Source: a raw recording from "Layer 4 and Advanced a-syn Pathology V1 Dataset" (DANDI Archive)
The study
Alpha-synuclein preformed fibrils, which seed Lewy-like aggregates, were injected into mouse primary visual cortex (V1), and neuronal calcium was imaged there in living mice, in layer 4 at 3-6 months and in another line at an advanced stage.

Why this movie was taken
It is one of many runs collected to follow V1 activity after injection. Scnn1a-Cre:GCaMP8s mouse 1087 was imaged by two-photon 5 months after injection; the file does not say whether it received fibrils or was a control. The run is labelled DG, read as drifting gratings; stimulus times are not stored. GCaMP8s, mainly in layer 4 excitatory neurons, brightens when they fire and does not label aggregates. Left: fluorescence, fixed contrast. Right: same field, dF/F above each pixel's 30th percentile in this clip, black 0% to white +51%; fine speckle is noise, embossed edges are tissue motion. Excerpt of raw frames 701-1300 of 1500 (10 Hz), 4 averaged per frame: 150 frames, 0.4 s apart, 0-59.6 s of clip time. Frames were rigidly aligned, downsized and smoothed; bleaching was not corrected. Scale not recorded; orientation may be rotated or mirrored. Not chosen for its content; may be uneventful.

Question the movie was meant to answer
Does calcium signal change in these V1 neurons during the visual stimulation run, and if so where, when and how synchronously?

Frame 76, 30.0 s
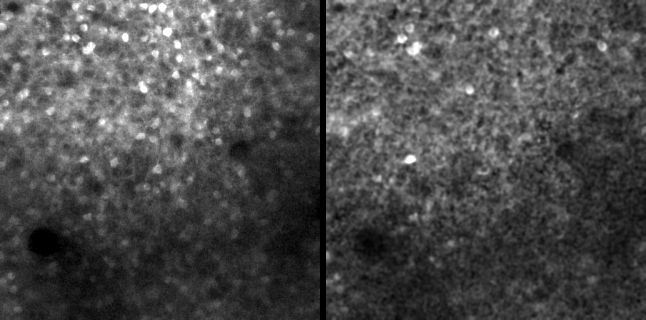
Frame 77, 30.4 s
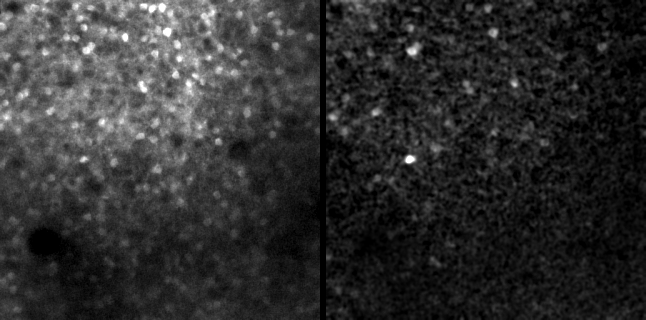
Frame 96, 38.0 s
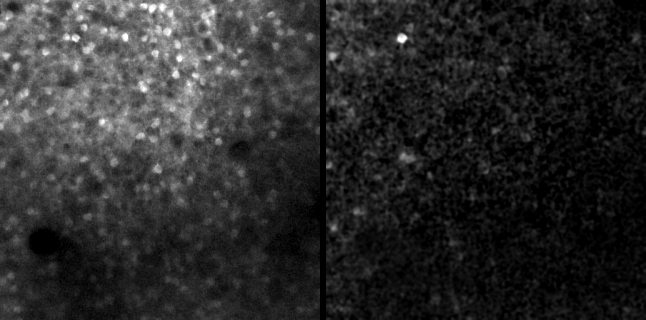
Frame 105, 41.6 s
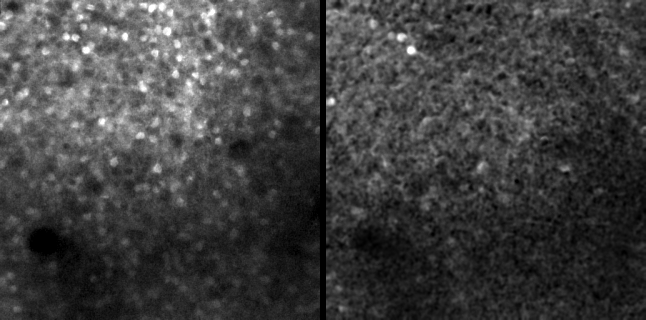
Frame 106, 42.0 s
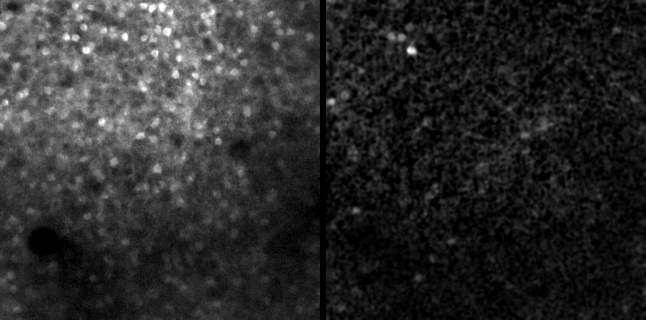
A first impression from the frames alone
One fixed local cluster is reused for half a minute while its most active cell changes. Seen: matching positions across the sheets suggests that events the notes treat separately belong to one small patch. These are the cluster at 30.0-32.0 s, the soma at 38.0 s, the trio at 38.8-42.0 s, the touching pair at 45.2-45.6 s and the brief burst at 55.2-57.6 s. A different member is strongest at 30, 38, 41.6-42 and 56 s, and one member was also faintly raised at 8.4-9.6 s. Inference: neighbours could share input or excite each other, with adaptation or inhibition passing the lead between them. This would be local structure within activity the notes call scattered. Spillover between touching cells and selective matching by eye are the main alternatives.

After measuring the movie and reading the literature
Neighbouring visual neurons fire in mixed order
A patch of five neighbouring nerve cells in one movie of mouse visual cortex lights up repeatedly with different cells brightest, but the lead changes no more often than unrelated timing would give, and the slight tendency to fire together is no stronger than in many other patches of active cells.

First, what could not be tested. Stimulus times and behaviour are not stored, the mouse's injection group is not given, and the same cells could not be found in its other runs. Shared grating preference, behavioural state and any fibril effect are therefore open. So is ordering faster than 0.4 s, because four raw frames were averaged; the 60 s excerpt holds only four main episodes.

The patch is real. Five cell bodies, within about 26 by 24 pixels, brighten at fixed positions in the raw fluorescence and in the rise-above-baseline panel. Dividing each by its surround removes most of the whole-field flicker and leaves clear transients in 5 of 5. C leads at 30.4-32.8 s, B at 38-40.4 s, C again at 42 and 45 s, and A from 54.8 s. The reader joined the episodes correctly, but 30 s and 42 s share a leader, the last burst lasts about 5 s, and members fire before 30 s too. Alignment, smoothing and averaging could blur timing but would not produce single-cell transients; A stays bright while its neighbour B is flat.

Does one cell pass the lead to the next? Sliding the traces independently gives as many leader changes as observed (7 against 7.9), while a planted relay is detected. Members overlap more than chance, not less. Against my reading, B-C and C-D (2 of 10 pairs) show lagged correlations above chance, with B 1.2 s before C, and event alternation is near significance (p 0.07). There is no fixed order, since C leads both before and after B.

Do they share input? Weak coactivity is supported: mean r 0.13, still 0.14 after disjoint surrounds and removal of the population mean, and 0.10 without the 30 s episode. But 17 of 81 patches of active neighbours match it, and A takes little part. The patch also has the most events in the movie: clear at a loose threshold, marginal at a strict one, in the top 1-4% by active time. It was picked by eye. In the same window, 0 of 5 other movies had a hotspot above chance; one did over its whole clip.

My inference is a chance neighbourhood of responsive neurons with a little common drive. The nearest papers opened, PMC4974656 and PMC5078743, already report weak local similarity in mixed mouse V1. What remains is one patch's unordered sequence, which independent timing reproduces.

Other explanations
1. Local functional microcluster with shared drive or mutual excitation beyond other patches: about 14%. For: the event excess and weak coactivity above. Against: equal r in 17 of 81 active patches; A nearly unrelated to the others (r -0.17 to 0.15 over the two local normalisations); no clear short-range rise across the field (r -0.02 at 8-13 px, 25 pairs; 0.02 at 13-20 px, 74 pairs); patch chosen after viewing.
2. Adaptation or inhibition passing the lead: about 5%. For: B-C and C-D best-lag correlations exceed shifts (2 of 10 pairs, p below 0.01 each, B before C by 1.2 s, D before C by 2.0 s); event alternation p 0.07. Against: leader changes at chance, overlap raised, C leads both before and after B, 8 of 10 pairs show no lagged link.
3. Spillover or neuropil as the whole account: about 4%. For: touching C-D r 0.35; A averages 0.10 while B is strong; r rises to 0.25 if only the whole field is divided out, so neuropil adds to it. Against: A-to-B and C-to-D tests near zero; r survives disjoint surrounds.
4. Flicker, focus or processing: about 2%. The 30.0 s frame carries a +16% global rise, but C, D and E stay raised at 30.4 s when it is +3%.

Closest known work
Nearest: PMC4974656 (opened, passages): nearby excitatory cells in mouse V1 have weakly similar tuning, length constant about 38 um. Same: weak local similarity within mixed activity. Differs: tuning from long stimulus sets; the passages read do not treat changing leaders.
PMC5078743 (opened, passages): weak, partial clustering of orientation preference in minicolumns, including layer 4, within a salt-and-pepper arrangement. Differs: mainly vertical and stimulus-aligned.
PMC8643497 (opened, passages): striatal fibril seeding; pairwise correlation raised in somatosensory cortex during whisking, not while stationary. Differs: area and injection site; not local patches; this mouse's group is unknown.
PMC8376248 (abstract only): coactive groups in layer 2/3 visual cortex, stable or transient over weeks. Differs: not defined by adjacency.
PMC5823956 (abstract only): neighbouring cells and neuropil contaminate soma signals; a removal tool.
Left as new: only one patch's unordered sequence of leaders, which chance reproduces.

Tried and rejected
Automatic segmentation merged C and D, so the first target score (27 events) counted a soma twice; redone with four unique somata. The nearest-four comparison favours a hand-picked patch; replaced by best-four-in-radius. Centring on the median instead of the 30th percentile leaves 17 whole-clip events in the four target cells (27 before), none negative, so event counts depend on baseline. Field-wide clustering of active cells: none in this movie (0.442 against 0.421 ± 0.023), but one other movie, other2, is above chance (0.614 against 0.544 ± 0.024), and touching pairs correlate in two (r 0.20, 6 pairs; 0.17, 8 pairs), possibly one cell split. No clear periodicity to stand in for stimulus times. No field match to this mouse's other runs. A shared annulus could have created the coactivity; tested with disjoint surrounds and rejected.

